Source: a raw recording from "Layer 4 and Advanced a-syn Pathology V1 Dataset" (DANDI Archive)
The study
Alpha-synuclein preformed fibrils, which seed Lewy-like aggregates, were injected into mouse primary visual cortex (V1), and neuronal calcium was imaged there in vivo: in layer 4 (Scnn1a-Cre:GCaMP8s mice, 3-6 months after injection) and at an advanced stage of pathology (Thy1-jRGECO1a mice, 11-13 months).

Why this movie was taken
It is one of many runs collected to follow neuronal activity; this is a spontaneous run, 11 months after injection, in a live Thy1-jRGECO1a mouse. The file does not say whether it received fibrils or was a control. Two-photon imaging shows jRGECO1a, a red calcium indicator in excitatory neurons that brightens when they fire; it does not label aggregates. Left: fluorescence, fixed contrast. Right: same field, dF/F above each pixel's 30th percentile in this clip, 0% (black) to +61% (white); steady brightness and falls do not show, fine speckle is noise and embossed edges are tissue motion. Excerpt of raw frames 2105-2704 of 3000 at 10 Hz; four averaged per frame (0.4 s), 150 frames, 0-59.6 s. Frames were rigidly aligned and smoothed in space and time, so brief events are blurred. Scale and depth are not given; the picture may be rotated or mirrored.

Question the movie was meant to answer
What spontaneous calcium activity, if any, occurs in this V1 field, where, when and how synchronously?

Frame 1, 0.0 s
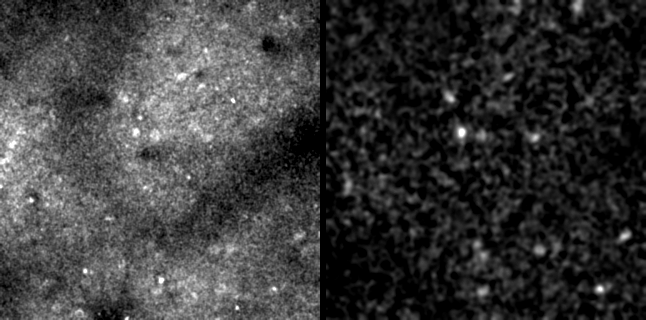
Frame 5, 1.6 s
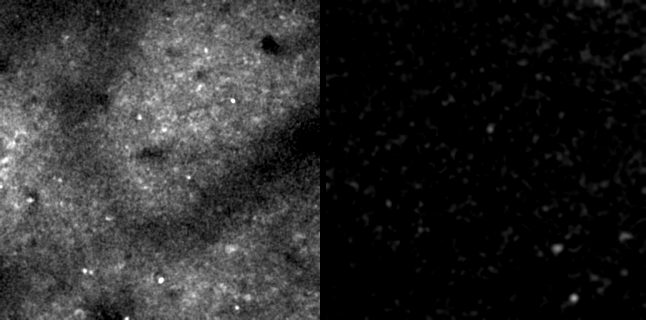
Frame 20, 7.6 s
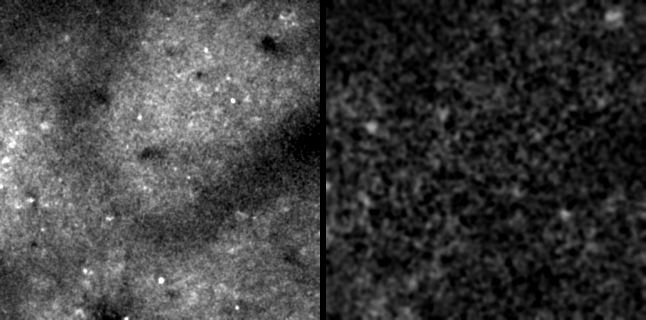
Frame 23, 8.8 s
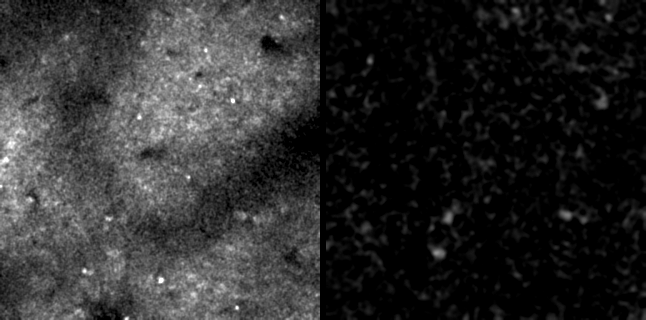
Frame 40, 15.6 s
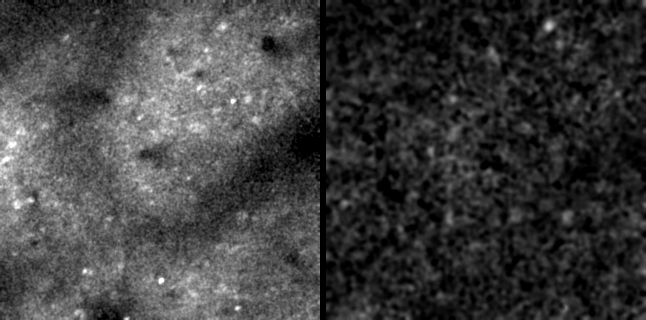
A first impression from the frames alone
A second recurring group is active early and late but not seen in the shared episode. Seen: the right-of-centre site, its neighbour below and the separate lower-right site are raised together at about 3.2 and 6.8 s. All three are raised again at 49.2 s, and parts of the group at 0.0, 50.8 and 56.0 s. None stands out in the sheets from 24.4 to 29.2 s, when up to 20 other sites are active. The notes treat the right-of-centre site as a lone sustained cell. Inference: these may be a loosely coupled group that alternates with the left-hand group, so the patch would switch between ensembles instead of firing as random single sites. In other V1 work, spontaneous activity recruits recurring ensembles. The two neighbours could also be profiles of one neuron, but the lower-right site is far away. One minute gives few repeats, and sites were matched by eye.

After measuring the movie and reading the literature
Three co-active cells, quiet during a shared burst
In one minute of spontaneous activity in mouse visual cortex, three small sites brightened in overlapping bouts early and late (all three together in 3 of 9 bouts) and were quiet in the one large shared episode, which is too little to show that two groups of cells take turns.

The test that would decide alternation, correlation and exclusion over all 3000 raw frames, cannot be run here; only 600 raw frames (150 averaged) are available, with one large shared episode. The available tests leave alternation unproved.

What is seen is sound. Three compact sites brighten by about 40-90% at peak. All three are active together in 3 of 9 bouts (3.2, 6.8 and about 49-50 s), two of them in 4 of 9, and 2 of 9 are not shared. During the busiest stretch, which 26 of 40 sites join, none of the three rises. An artificial event of a third the usual size would have shown. Focus or motion does change slightly then, but the sites had been silent for 16 s beforehand.

The coupling is supported pairwise and weaker as a trio. Correlations of 0.47-0.70 exceed circular shifts and phase-randomised traces. Yet corrected for choosing among 9,503 triplets the trio is unremarkable (p 0.67), and in the late bout alone no pair is significant. A and B are not one neuron, since each sometimes fires without the other.

Alternation has mixed evidence. For it: correlation with the shared group is -0.44, cluster-corrected p 0.051; overlap with frames having six or more other active sites is 1 of 46 (p 0.04); and this is the only one of 89 tight triplets wholly silent in the episode. Against it: stricter thresholds give p 0.17-0.33; phase randomisation gives 0.087; correlation falls to -0.29 outside the episode and -0.13 without slow drift; a random window misses all three 42% of the time; 14 of 40 sites also sat out. At 35.2 s B fires with three cells of the other group.

Co-active sets exceed chance in all 5 other movies. Anticorrelated clusters appear in 2 of 5, one after correction. The same cells could not be found in the mouse's other runs.

Processing could shape the result. Averaging and smoothing blur about a second and inflate correlation, though shifted surrogates share that blur; a one-minute excerpt can make slow traces look grouped or opposed. It cannot create compact events at separate sites.

Recurring spontaneous ensembles in V1 are known (PMC8376248), as are cells inactivated in stimulus ensembles (PMC11015011). New here is only one more small example. Mechanism, behaviour and pathology are untested; my reading, loosely coupled cells that skipped one population episode, is inference.

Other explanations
1. True alternation of two ensembles (first reader), about 15%. For: r -0.44 to the shared group, below all tested shifts; overlap p 0.04 at one threshold of four; anticorrelated clusters in two spontaneous movies. Against: one large episode; phase-randomised p 0.087; r -0.29 outside f57-86; high-passed r -0.13; placement chance 42%; B fires with L1, L2 and UR at 35.2 s.
2. Slow arousal, running or eye-state differences giving groups their own epochs, about 30%, overlapping the favoured account. For: activity lies in two blocks. Against: faster coupling also exists (high-passed r 0.34-0.50). Not testable: behaviour not in the file.
3. Chance grouping of slow traces chosen after looking, about 15%. For: triplet-corrected p 0.67; late-bout r not significant. Against: A-B, A-C and B-C each exceed circular shifts, and the reader picked the sites from frames, so the best-of-all correction is conservative.
4. Focus or motion hides the sites in the episode, about 5%. For: f62-74 matches the median image least (0.886 against 0.916-0.933) and 7 of 8 stable puncta lose linear contrast, up to about 25%. Against: already silent at f21-61 in normal focus; mean residual shifts under 0.2 px per epoch and under 0.5 px per frame; a 30%-size event would be detected.
5. A and B are two profiles of one neuron, under 5%. Against: A:B is 46:9 at f2, 2:40 at f89, 46:6 at f102.

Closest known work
Nearest: PMC8376248 (opened, passages read): two-photon imaging of layer 2/3 in awake mouse visual cortex finds about 4.6 ensembles per spontaneous session, above shuffled data, some lasting weeks. Same: recurring co-active groups in spontaneous V1 activity. Differs: GCaMP6, more cells, longer recordings; passages read do not test exclusion between ensembles. Left as new: only that one trio was quiet in one episode in this mouse.
PMC11015011 (opened, passages read): V1 ensembles that include selectively inactivated 'offsemble' neurons. Same: some cells silent while others are co-active. Differs: defined during visual stimuli, inhibition inferred from faster decay.
PMC8643497 (opened, passages read): fibril-seeded mice, S1 layer 2/3; more spontaneous activity, higher pair correlation during whisking but not in stationary epochs. Same: fibril model and pairwise calcium correlations. Differs: striatal seeding, S1, nine months; no alternation in passages read.
PMC13171287 (not opened, abstract only): soloists and choristers with cortical state in macaque V1/V4. Same: unequal coupling to the population. Differs: species and method.
PMC8853659 (opened, passages read): human MEG and pupil; background only.

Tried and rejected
Neuropil over-subtraction (raw traces also flat). Lateral drift. Lost sensitivity in the episode (injection). One neuron seen twice (ratio varies). Field matching by translation, rotation and flip (none). Circular shift alone judged too lenient for exclusion because f120-150 and f1-20 join on wrapping; placement, phase-randomised, cluster-corrected, triplet-corrected and overlap tests added. Not possible here: the full 3000-frame trace test the first reader proposed.

